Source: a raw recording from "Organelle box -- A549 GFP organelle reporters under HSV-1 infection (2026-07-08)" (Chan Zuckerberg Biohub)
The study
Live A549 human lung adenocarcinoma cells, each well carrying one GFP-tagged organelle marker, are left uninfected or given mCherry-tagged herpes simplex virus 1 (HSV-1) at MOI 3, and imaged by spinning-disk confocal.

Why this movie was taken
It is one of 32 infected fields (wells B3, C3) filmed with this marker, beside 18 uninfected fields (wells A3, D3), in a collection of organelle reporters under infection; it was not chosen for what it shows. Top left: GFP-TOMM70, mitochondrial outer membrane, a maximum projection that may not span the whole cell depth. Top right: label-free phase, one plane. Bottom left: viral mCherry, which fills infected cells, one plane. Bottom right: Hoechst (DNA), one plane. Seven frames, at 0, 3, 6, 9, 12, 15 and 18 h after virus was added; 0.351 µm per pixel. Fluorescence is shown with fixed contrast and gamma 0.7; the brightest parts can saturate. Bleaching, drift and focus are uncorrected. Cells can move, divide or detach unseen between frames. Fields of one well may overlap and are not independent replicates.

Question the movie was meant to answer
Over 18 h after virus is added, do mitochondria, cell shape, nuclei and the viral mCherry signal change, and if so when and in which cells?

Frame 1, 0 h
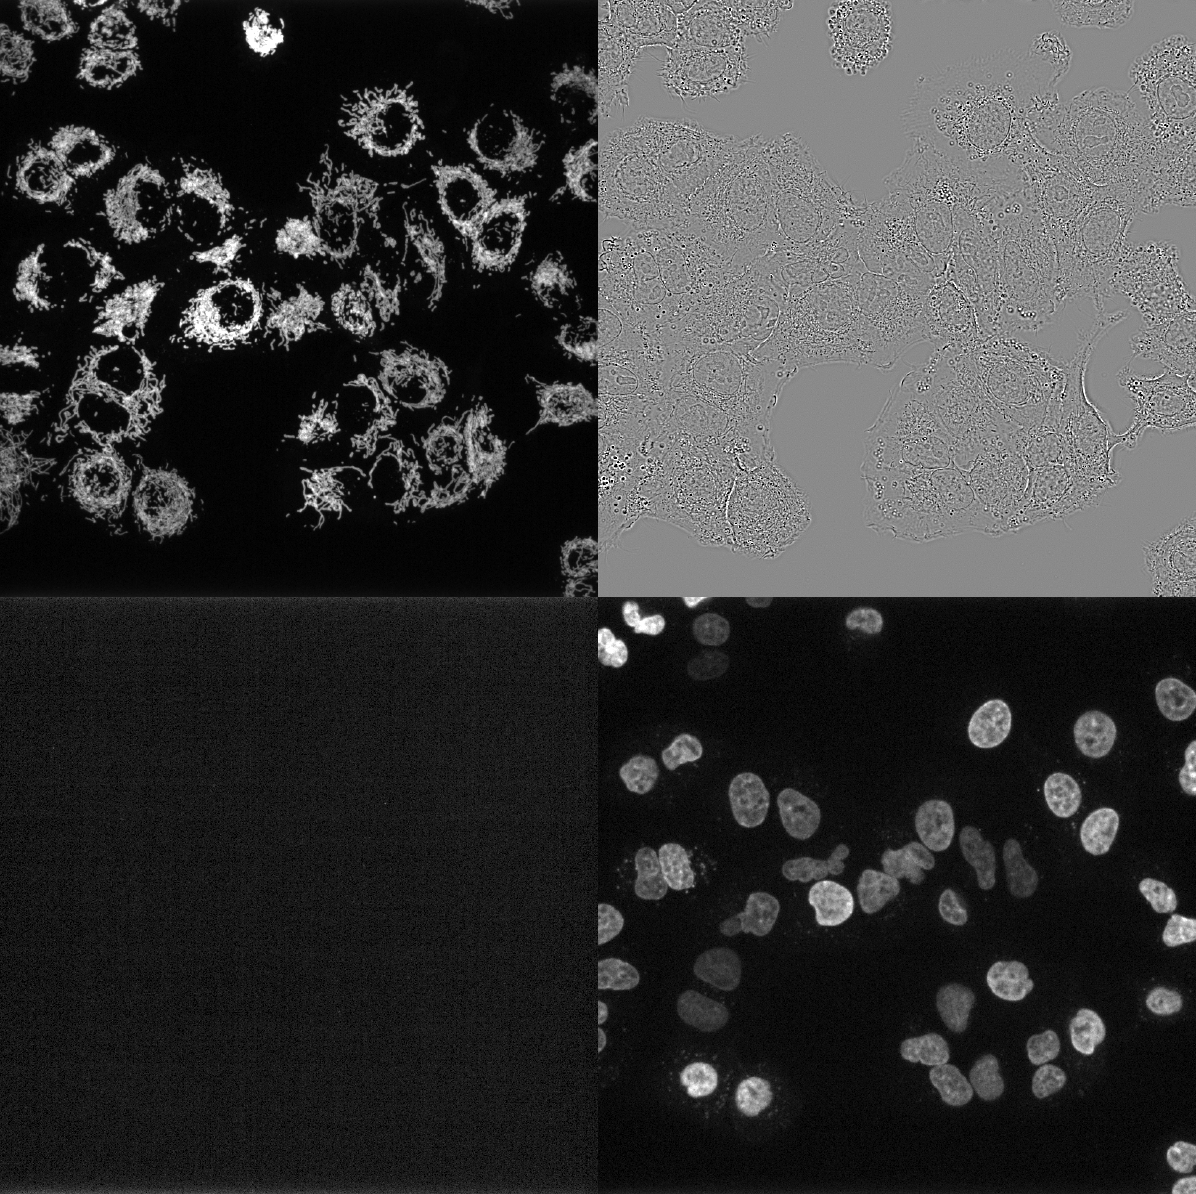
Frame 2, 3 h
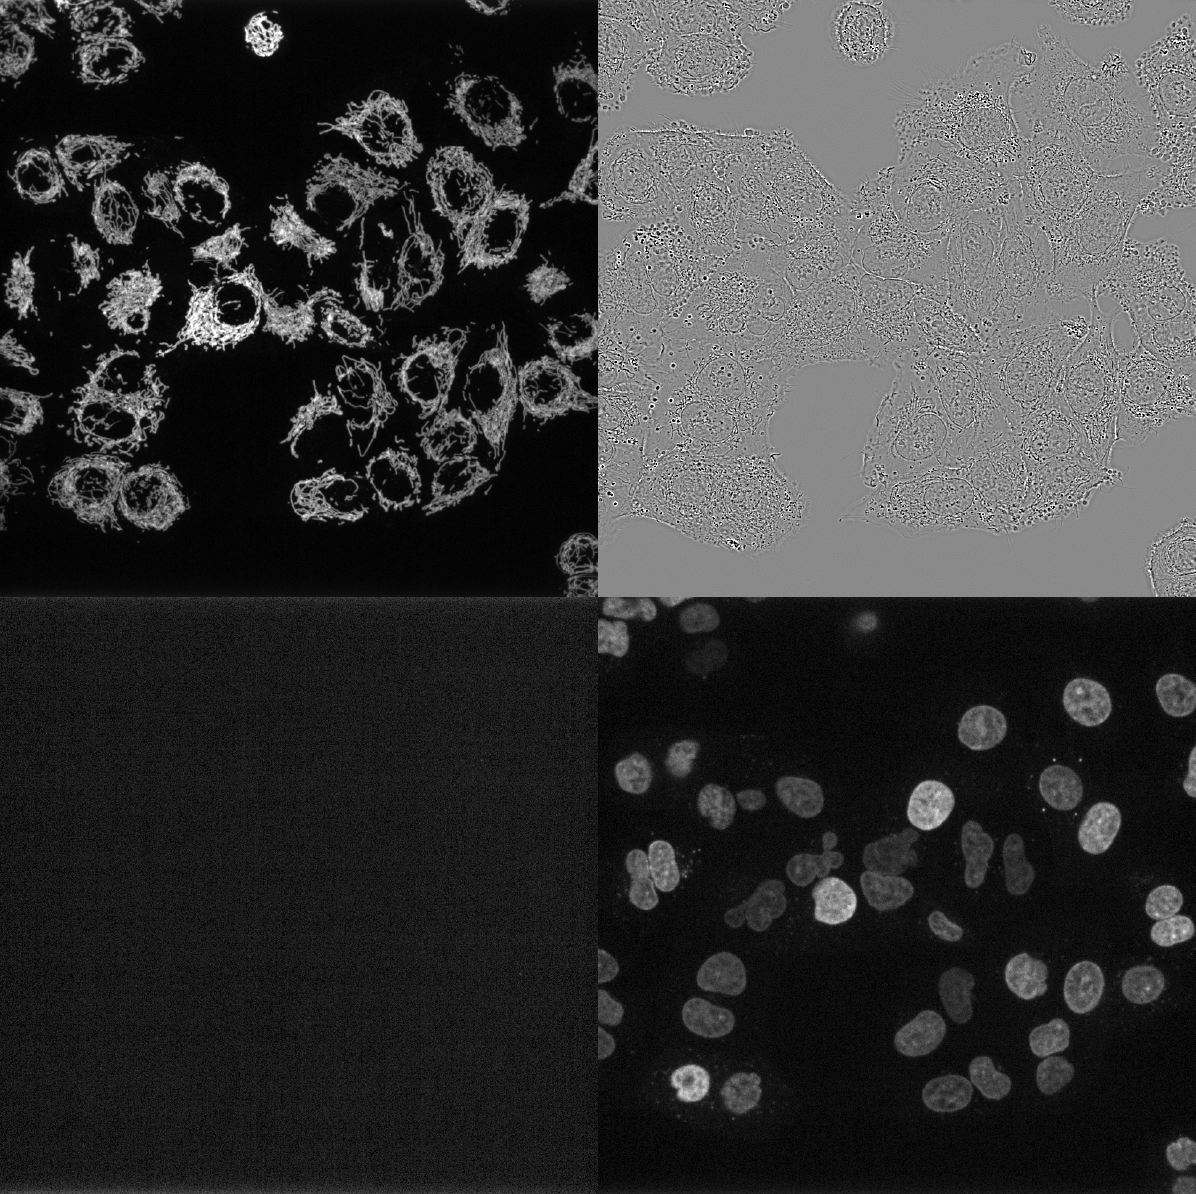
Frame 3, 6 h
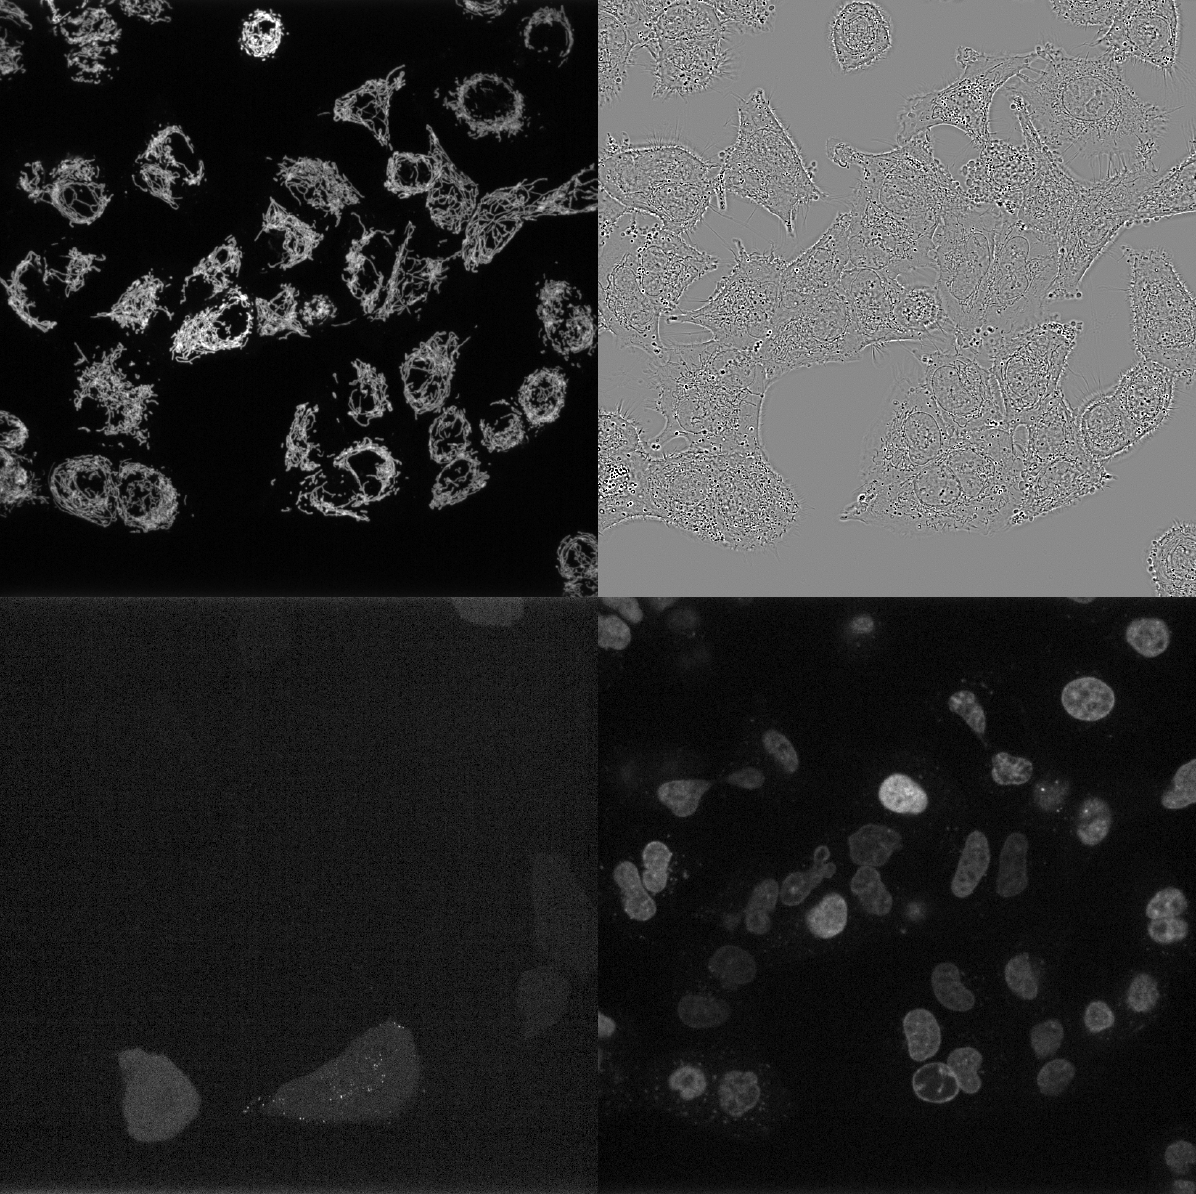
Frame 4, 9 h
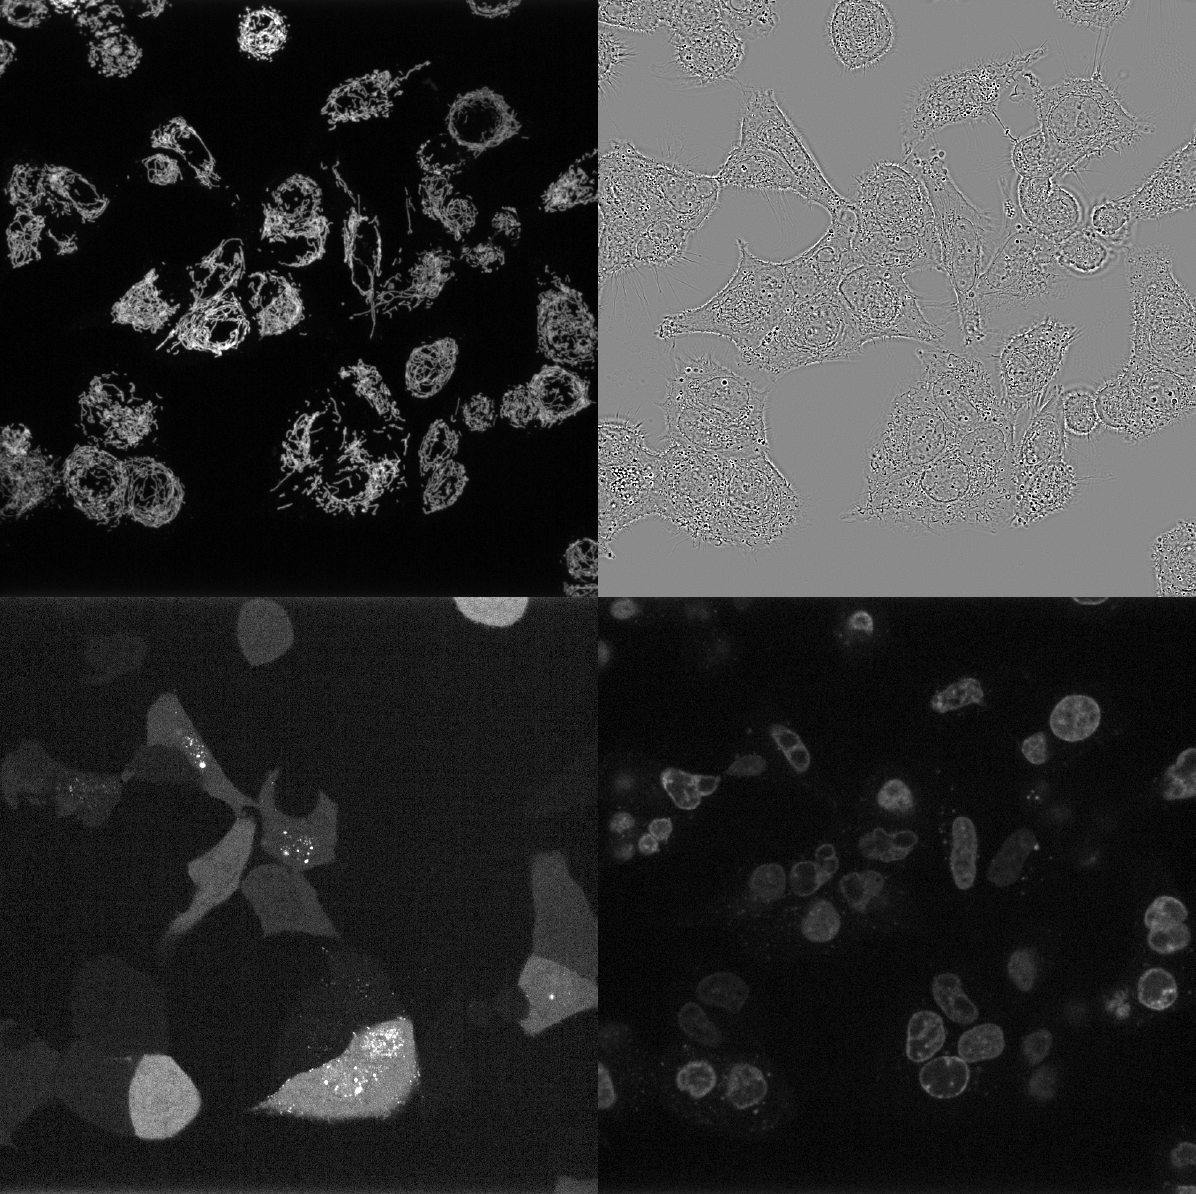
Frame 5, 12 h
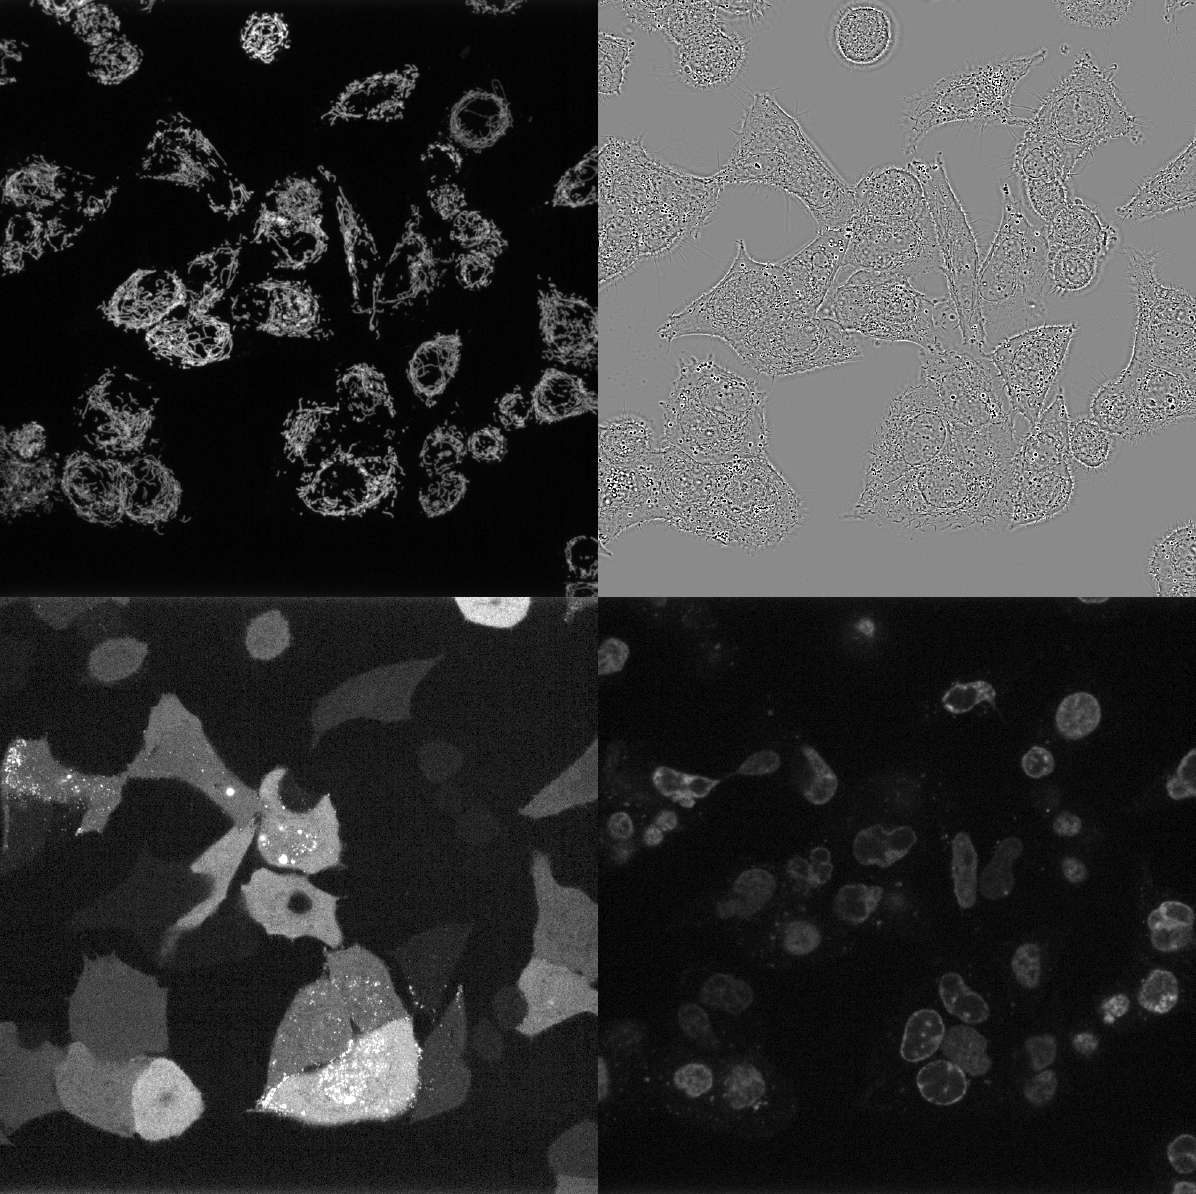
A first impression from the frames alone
Mitochondria lengthen before viral mCherry is detectable, then return toward baseline late. Seen, with field measurements given in the notes: TOMM70 threads are longer by 3 h and about a fifth longer at 6 h, including in mCherry-negative cells, and near the starting length at 18 h. The notes report this in two other infected fields and not in three uninfected fields. Inference: an early response to virus entry or inoculum, an antiviral signalling state or early viral gene products could favour fusion or stretch mitochondria along microtubules, followed by altered fission late. As cells also retract, geometry could contribute. Replication is limited to a few fields and wells.

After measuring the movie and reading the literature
Mitochondria lengthen before herpes reporter shows, then shorten
In three of three filmed fields of lung cancer cells given herpes simplex virus, mitochondria looked longer and better connected by 3 hours, before the viral red signal could be seen, and shortened again later, while none of three uninfected fields showed the early lengthening; whether the virus or the fluid it came in causes it is untested.

Three of three infected fields, and none of three uninfected ones, show mitochondria lengthening within 3 h. The decisive test of cause, wells given virus-free or inactivated inoculum, does not exist in this record, so the finding is a timed difference between wells, not proof of a viral effect.

At 0 h the TOMM70 network is a dense ring of short rods around each nucleus. At 3 h threads are longer, at 6 h many cells carry long radiating filaments, and by 15-18 h many hold short pieces. In the main field free thread ends per length fall 16% at 3 h and 17% at 6 h, and are back near the start at 12-15 h. Two fields from the other infected well fall 13-14% and 9-19%; uninfected fields change 0 to +5%. Traced threads, four thresholds and density-matched blocks agree. Some cruder measures do not: branch segments barely moved in the main field, weighted component size rose in two uninfected fields too, and line persistence overlaps one uninfected field at 6 h.

The lengthening precedes detectable mCherry. At 3 h the signal is at background in all three fields, and in one (B3_2) still at 6 h; reporter-negative regions alone show the full effect. At 9 h reporter-positive regions have shorter threads than negative ones in 3 of 3 fields (p=0.011). That link is moderate: positive regions are also denser, blocks are not independent cells, and the continuous correlation is significant in one of three fields. The late state ends 9-12% above the starting free-end level, but two of three uninfected fields drift up 7-10%, so overshoot is not established.

The most likely cause is a response to viral entry or immediate-early infection. A medium or serum change with the inoculum remains open, and Hoechst already falls faster in infected wells by 3 h. Cell angularity probably adds stretch at 6 h. Maximum projection can join crossing threads and inflate connectivity; uninfected fields shared it, density matching keeps the effect, and long isolated threads are visible, but 3D stacks were not available. Fusion and fission were not observed.

HSV-1 elongation is known, nearest in MEFs from 4 hpi, also in U2OS and late-stage fibroblasts. Fragmentation or fusion inhibition is known at 16-18 hpi. What remains new is the order: by 3 h ahead of the reporter, then reversal, in one live A549 population, from two wells per arm.

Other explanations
(1) Inoculum or medium change (serum, conditioned medium, wash), about 23%. For: onset by 3 h before reporter; Hoechst falls faster in infected wells by 3 h (36-42% vs 16-24%), so those wells already differ; starvation is a cited cause of elongation. Against: does not by itself predict shorter threads in reporter-positive regions. Not excluded.
(2) Cell shape, about 12% as sole cause, probably a contributor at 6 h, when cells are angular with radiating threads. At 3 h mitochondrial footprint per nucleus changes +3, +10, +17% in infected and +14, +29, 0% in uninfected fields, so spreading does not separate the groups, and density matching keeps the effect. Cell height was not measurable.
(3) Projection or imaging artefact, about 3%. A maximum projection joins crossing threads, and flatter or sparser cells can look better connected; this can inflate absolute length and could add to the effect. Against its being the whole: same projection in uninfected fields; density-matched result; long isolated threads visible by eye; dimming, blur and threshold controls.
(4) Chance or well position, about 2%: two wells per arm; all six fields start alike (10.4-10.9).

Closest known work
Nearest: PMC11045090 (opened), PLoS Pathog 2024: in HSV-1-infected MEFs elongated mitochondria appear at 4 hpi and increasingly at 8 hpi; SBF-SEM length 2.0 to 2.8 µm at 8 and 2.9 at 12 hpi. Same: early elongation. Differs: fixed time points, other cells, elongation persists to 12 hpi, no reporter ordering; its rise in number at early infection was read as fragmentation followed by late fusion.
PMC9262197 (opened), PLoS Pathog 2022: U2OS, elongated and branched mitochondria at early and late stages; confocal at 6 and 16 hpi, MOI 3. Differs: early cells already express ICP0; elongation persists; no reversal.
PMC7948757 (opened), J Biol Chem 2021: in HFF, heterogeneous separate mitochondria at stage 1 become elongated networks by stage 4. Differs: opposite order to here; links elongation to RIG-I/MAVS.
PMC8609356 (opened), mBio 2021: fragmentation in THP-1 at 18 hpi; cites hyperfusion in a mouse model. Matches the late phase only.
PMC13585023 (opened), bioRxiv 2026: L-OPA1 loss, MFN2 down-modulation, smaller network at 16 hpi, fusion inhibited. Matches late shortening; no early elongation in the passages read.
Left as new: elongation by 3 h, ahead of the reporter, then shortening as the reporter rises, in one live A549 population. Papers were read by passage, not in full.

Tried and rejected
Branch-only segment length and length-weighted component size did not separate the groups reliably; crossings chop or join threads. Line persistence moved 1-2% with one uninfected field overlapping at 6 h. Free-end density and traced threads were therefore preferred, a choice made after seeing the first measures, though free ends were among the first set and agree with it. One script failed on a library argument. mCherry-negative values at 15-18 h rest on about 10% or less of the skeleton (mostly cell edges), and the 15 h permutation result (p=0.0008) on five blocks; neither was used. Not done: per-cell tracking, density matching of the 9 h contrast, the remaining 44 fields.

